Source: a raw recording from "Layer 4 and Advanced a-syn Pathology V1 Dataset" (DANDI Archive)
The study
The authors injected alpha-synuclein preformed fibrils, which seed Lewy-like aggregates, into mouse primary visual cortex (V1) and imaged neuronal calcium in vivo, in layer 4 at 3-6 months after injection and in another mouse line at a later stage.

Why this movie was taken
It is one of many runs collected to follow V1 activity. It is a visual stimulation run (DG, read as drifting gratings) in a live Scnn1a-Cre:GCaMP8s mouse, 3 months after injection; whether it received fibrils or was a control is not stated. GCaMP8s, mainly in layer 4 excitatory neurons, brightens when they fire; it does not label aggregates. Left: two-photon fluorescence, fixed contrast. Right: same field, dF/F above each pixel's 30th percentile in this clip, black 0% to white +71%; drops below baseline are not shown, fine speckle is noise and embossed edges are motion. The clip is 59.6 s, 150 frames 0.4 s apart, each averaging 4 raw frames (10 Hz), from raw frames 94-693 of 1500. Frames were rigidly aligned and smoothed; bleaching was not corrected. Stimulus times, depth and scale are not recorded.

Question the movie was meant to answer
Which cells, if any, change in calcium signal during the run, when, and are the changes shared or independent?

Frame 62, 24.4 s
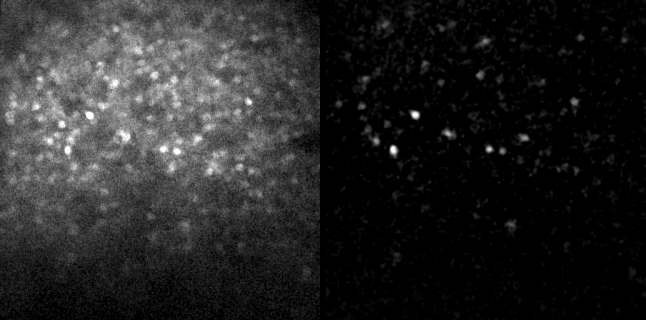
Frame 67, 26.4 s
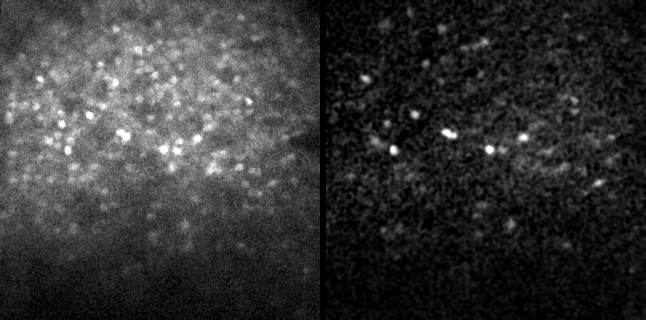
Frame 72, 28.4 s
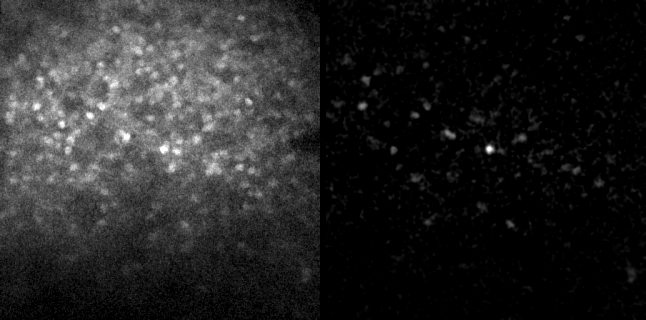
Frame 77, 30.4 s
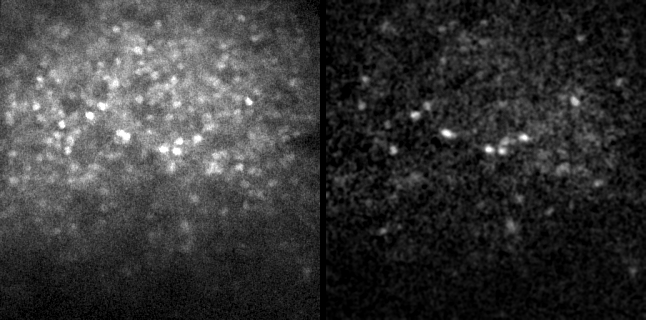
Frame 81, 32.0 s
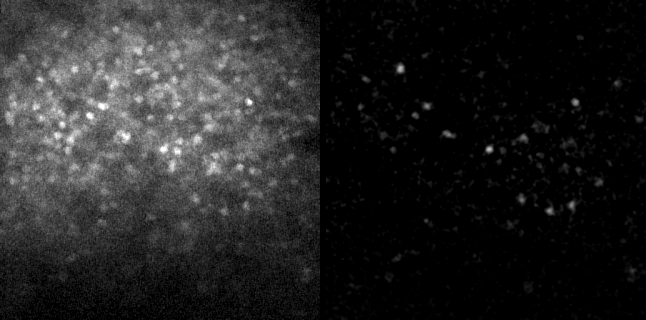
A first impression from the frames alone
One partly overlapping neuron set is re-recruited on about five successive shared cycles, then drops out. Seen: many of the same somata are bright near 22, 26, 30, 34 and 37 s. They are faint or absent as a group at 16.4-18.4 s and after 40.4 s, and a different mix dominates before and after. Established: many V1 neurons are orientation or direction tuned, so if each roughly 4 s cycle showed a new direction, the active set should change each cycle. Inference: either one grating or a narrow range was repeated for about 20 s, or a slower state (recurrent ensemble, arousal, gain) holds one set available across several cycles. The roughly 20 s persistence on top of the roughly 4 s rhythm is not explained by the background. Slow axial drift bringing this set into focus is the main rival.

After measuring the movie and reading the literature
One cell group stays bright for 20 seconds
For about 20 seconds, 11 cells in a mouse's visual cortex were brighter than at most other times, but instead of flashing five separate times they mostly stayed bright with shallow dips, and similar sudden changes in which cells are active occur in all five other movies checked, including one of spontaneous activity.

What could not be tested comes first. The stimulus times, running, pupil and focal depth are not recorded, so the cause of the event is open. The unit counted is 11 cells in one 60 s excerpt of one run.

These 11 cells are raised from about 20 to 39 s, and all 11 are lower at 40-44 s. The field's active pattern at 20-28 s resembles that at 30-38 s (r=0.46), then reverses across 40 s (r=-0.41). So one partly overlapping set does last about 20 s. It is not exclusive: only 5 of 11 cells are more than twice as bright in the block as in all three comparison windows.

The "five cycles" are mostly dips in a sustained rise. In the soma core 39 of 44 troughs stay above half amplitude. Because the core is clipped, I repeated this on unclipped flank pixels: 30 of 44 troughs remain clearly raised, but 27 of 44 lie below both neighbouring peaks. Cycle-related modulation is therefore real but partial. The whole field pulses at about 4 s, and the display cuts off below zero, which exaggerates the flashes. Averaging over 0.4 s could not create the 20 s rise.

The set does not start together (p=1.0). Its shared end is not significant alone (p=0.10). The change at about 41 s is field-wide: it is significant in the other 104 cells (p=0.003). All five other movies, including the spontaneous one, have at least one such switch, and pattern similarity fades over about 10 s in all six. So the event is ordinary here.

The 4 s rhythm is probably the grating cycle: it is the dominant neuropil period in 3 of 5 grating runs and not in the spontaneous run, but only one run is individually significant. One direction repeated five times could then give 20 s. Some switch spacings fit; staggered starts and the spontaneous run argue against it as the only cause. A slow internal or behavioural change, or independent slow firing, is my preferred inference.

Focus is not excluded. Static texture agrees least near this switch (42.0 s), tends to be low at switches in the other movies, and vessel contrast and alignment move slightly near 40 s. The texture change is small, and the losses are soma-sized spots among unchanged neighbours, so I give focus about 20%.

The nearest paper opened, PMC8376248, describes recurring V1 ensembles with and without gratings in layer 2/3. What remains new is one example of a 20 s rise in a layer 4-targeted line. No source paper was found.

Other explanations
1. One direction repeated for several 4 s trials (about 25%). FOR: about 20 s is five 4 s cycles; partial dips follow the cycle; significant switches are 21.2 s apart in rec_16239131, 42.8 s in rec_16239283, 20.4-25.6 s in rec_16238986. AGAINST: staggered starts with no shared onset; the spontaneous run has comparable switches (31.6 s apart); too few switches to test a period.
2. Axial focus shift (about 20%, raised after the last check). FOR: texture of non-active pixels is near its lowest agreement at the switch (41.2 s, r=0.971, lowest 4% of times; minimum 0.970 at 42.0 s), and tends to be low at switches in the other movies too (ranks 0.05-0.31 in 8 of 8). Vessel/neighbour ratio drifts 0.614 to about 0.632; alignment padding shows 1 px jitter around 39-46 s. AGAINST: the change in r is only 0.007 from the median (0.978); changes are discrete soma-sized spots among unchanged neighbours; fall times differ by cell. 'Non-active' pixels may carry weak activity, so the texture test cannot separate focus from activity.
3. Display artefact. Likely makes plateaus look like five flashes in the right panel (clips at 0 and +71%); does not make the 20 s rise, which is in the left panel after local background subtraction.
4. Specific recurrent ensemble re-ignited each cycle (about 5-10%, within the state account). FOR: partial dips and weak 4 s bumps. AGAINST: mostly sustained; the set's size is not above chance; no set-specific shared start or end.
5. Fibril pathology: untestable, injection not stated.

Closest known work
Nearest opened: PMC8376248 (passages). Ensembles in layer 2/3 of mouse V1 identified by similarity of co-active frames and circular-shift surrogates in 5 min spontaneous and evoked sessions, including 50 repeats of one grating. Same: partly overlapping co-active subsets recur with and without gratings. Differs: layer 2/3 and day-to-day stability; no 20 s plateau in the passages I read. Left as new: only an example in a layer 4-targeted line of 11 cells with a 20 s rise.
PMC11015011 (passages): evoked ensemble responses last 1.61 s and single cells 0.78 s in 2 s gratings; calcium decay constants of about 5.8 s outside stimuli. Much shorter than here, though slow decay can blur troughs.
PMC5519560 (passages): grating-evoked V1 neuropil signals are reliable and spatially coherent; closest to the 4 s rhythm; layer 2/3.
PMC7318612 (passages): axial motion mimics activity in V1 boutons; somata stated to be less sensitive.
PMC8643497 (passages): fibril seeding raises S1 activity and whisking-related synchrony; different area and question.
PMC7092962 (search result only): layer 4 V1 responds strongly to gratings.

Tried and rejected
- Five separate re-recruitments: rejected as the main description, kept as a partial dip (27 of 44).
- First peak/trough test: core and flank disagreed because the core is clipped and flank carries background; repeated with a neuropil weight fitted when the set is quiet. That fit assumes quiet later frames; (123,62), (106,103) and (102,249) are active later, so a shorter window was used.
- Set-specific shared end: not supported alone (p=0.10); an earlier draft implied more.
- Texture test as evidence against focus: withdrawn; texture agreement is low at switches in all six movies, and there is no known z-shift as a positive control.
- Block-size count: above chance before, not after, removal of the common signal.
- Fixed 20 s period: suggestive spacings, not tested.
- Residual in-plane shift: at most about 0.5 px after alignment, too small to remove a soma.
- Repeated or frozen frames: none.
- Making of the movie: 4-frame averaging spans 0.4 s and cannot make a 20 s rise. The 30th-percentile baseline and clipping affect only the right panel. The excerpt shows 60 of 150 s, so recurrence outside it is unknown.
Folder mapping: other6=rec_16239123, other4=rec_16239131, other2=rec_16239283, other3=rec_16238986, other5=rec_16239042.

